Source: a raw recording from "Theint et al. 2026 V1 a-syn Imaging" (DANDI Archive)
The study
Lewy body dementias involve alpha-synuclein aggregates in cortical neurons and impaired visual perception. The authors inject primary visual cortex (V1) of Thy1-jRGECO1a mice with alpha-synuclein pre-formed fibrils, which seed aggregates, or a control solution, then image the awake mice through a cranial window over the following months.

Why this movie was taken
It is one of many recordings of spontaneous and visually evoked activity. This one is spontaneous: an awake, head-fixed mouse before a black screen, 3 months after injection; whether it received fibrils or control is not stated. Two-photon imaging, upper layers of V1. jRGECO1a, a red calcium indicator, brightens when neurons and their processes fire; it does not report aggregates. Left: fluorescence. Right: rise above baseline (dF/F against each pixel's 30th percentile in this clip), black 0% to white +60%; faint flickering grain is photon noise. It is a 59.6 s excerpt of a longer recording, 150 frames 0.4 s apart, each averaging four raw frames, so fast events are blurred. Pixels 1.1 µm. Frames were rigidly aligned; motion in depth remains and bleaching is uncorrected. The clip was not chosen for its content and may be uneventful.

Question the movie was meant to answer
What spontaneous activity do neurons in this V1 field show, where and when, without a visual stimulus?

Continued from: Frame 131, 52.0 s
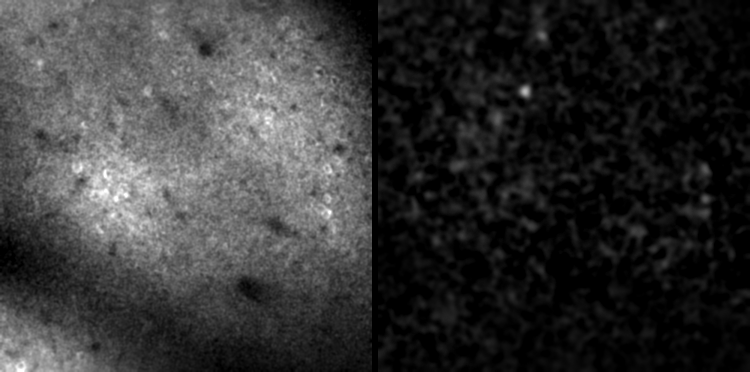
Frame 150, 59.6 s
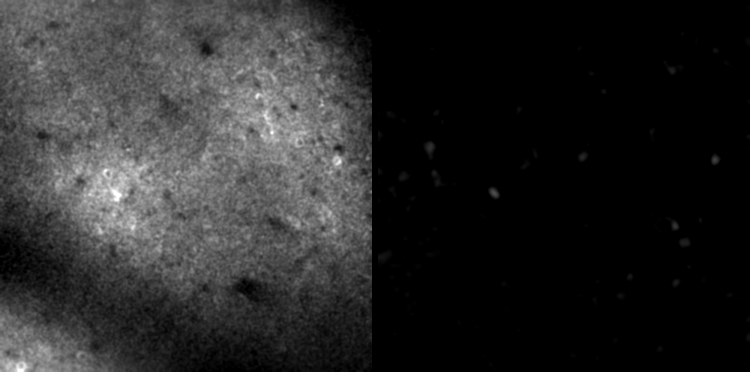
V1 activity lapses, then builds through a few neurons into a final broad rise before falling quiet again. The strongest cell at 52.0 s is nearly gone by 52.8 s. At 52.4 s the neuron near the far edge that fired at 25.6–27.2 s is active for one frame, and 54.4 s is nearly silent. A soma beside a vessel-like gap fires at 55.6–56.0 s and falls quiet. The central soma that was active from 5.6 to 9.2 s then bursts at 56.4–56.8 s, almost alone. From 57.2 to 58.8 s the soma beside the gap fires again, starting while the neuropil is low, and it is near baseline by 59.2 s. Two separate bouts of repeated spiking fit best.

By 58.0–58.8 s the neuropil rises and cells across the field join, including a cluster beyond the vessel shadow. At least six sites active here also fired at 12.8–14.8 s, far more overlap than with most other rises. A recurring group of co-driven neurons could explain this, but the quiet structures also resemble their earlier state, so the tissue probably returned to a similar depth. One of the six keeps a visible ring before and after its burst, which favours real firing.

At 59.6 s the diffuse signal is down by about 8% everywhere, while a ring beyond the shadow remains clear without raised dF/F and quiet cells keep their contrast, so defocus does not explain the final quiet.

Overall, this field shows sparse, irregular firing with brief broad rises, whose network origin remains uncertain.

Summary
In upper-layer V1, spiking lets calcium into neurons and jRGECO1a brightens, then dims as calcium is cleared; in other Thy1-jRGECO1a mice the signal halves in under 0.2 s (PMC6181368), so a cell can go dark within one frame. With only a black screen, recurrent, thalamic and arousal inputs probably drove most spikes. Activity was mostly sparse: a few somata fired in changing combinations, with lulls near 1.6, 18.0, 20.8, 24.8, 38.4, 46.4, 49.6, 54.4 and 59.6 s. Some signals lasted longer than one burst should. A soma across the vessel shadow stayed bright from 11.2 to 12.4 s, and another stayed strong from 25.6 to 27.2 s as the surrounding circuit quietened and recovered. Broader rises in neuropil and scattered somata came near 5.6, 8.8, 12.8, 15.2, 20.0, 27.2, 32.4–33.6, 36.0, 39.6, 42.0, 44.0, 47.0 and 58.4 s, most fading within one to two seconds; the 8.8 s rise was the largest. About seven sites were active per frame in the rises and fewer than one in the lulls. Tissue depth changed only slightly, most clearly at 12.8–15 s and again near 56–59 s, so most losses are better read as firing that stopped, while some cells seen in those two windows may have come into focus. Activity was somewhat higher in the first 20 s, though bleaching is uncorrected.

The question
The movie answers this partly. Without a visual stimulus, the field shows sparse, irregular somatic activity spread across most of the imaged tissue, interrupted by brief broad rises. The best evidence for where and when neurons fired comes from cells visible before or after brightening. The soma beyond the vessel shadow, in view throughout, fired at 5.2, 11.2–12.4, 15.2–16.0, 19.2–20.0, 21.2, 42.0–42.8 and 44.0 s, with no strong burst for about 20 s between. The soma near the far edge fired at 25.6–27.2 s and briefly at 52.4 s. The broad rises were field-wide, and quarters of the field rose by similar amounts, with the 8.8 s rise stronger on one side. Shared input is plausible, but nothing here measures it, and an overall brightness change could add to the diffuse part. Firing rates, fine synchrony and spread between cells remain unresolved because of 0.4 s averaging and slight depth movement. The movie cannot indicate treatment or a synuclein effect.

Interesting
1. Broad rises brought more active somata as well as brighter neuropil, without any matching jump in tissue position. That favours coordinated activity over movement, with moderate confidence. Running or arousal might drive it, although in darkness excitatory V1 neurons responded little to running (PMC5030095). Simultaneous running and pupil recording, a calcium-independent structural marker and fast volume imaging would test this.

2. At least six sites, including a soma beside a vessel-like gap, were active together both at 12.8–14.8 s and at 57.2–59.2 s. They may form a recurring group of co-driven neurons. Confidence is low to moderate, because the tissue was probably at a similar depth both times, which would bring the same cells into view. Longer, depth-corrected recordings of identified cells would test it.

3. One ring-shaped soma beyond the vessel shadow stays clear throughout without a distinct dF/F rise. It may be quiet with high indicator expression, have high resting calcium, or hold unresponsive indicator, since jRGECO1a accumulates in lysosomes in such mice (PMC6181368). Its visibility is clear, the explanation is a guess. Lifetime imaging with a suitable calcium sensor, or targeted electrical recording, could distinguish these.

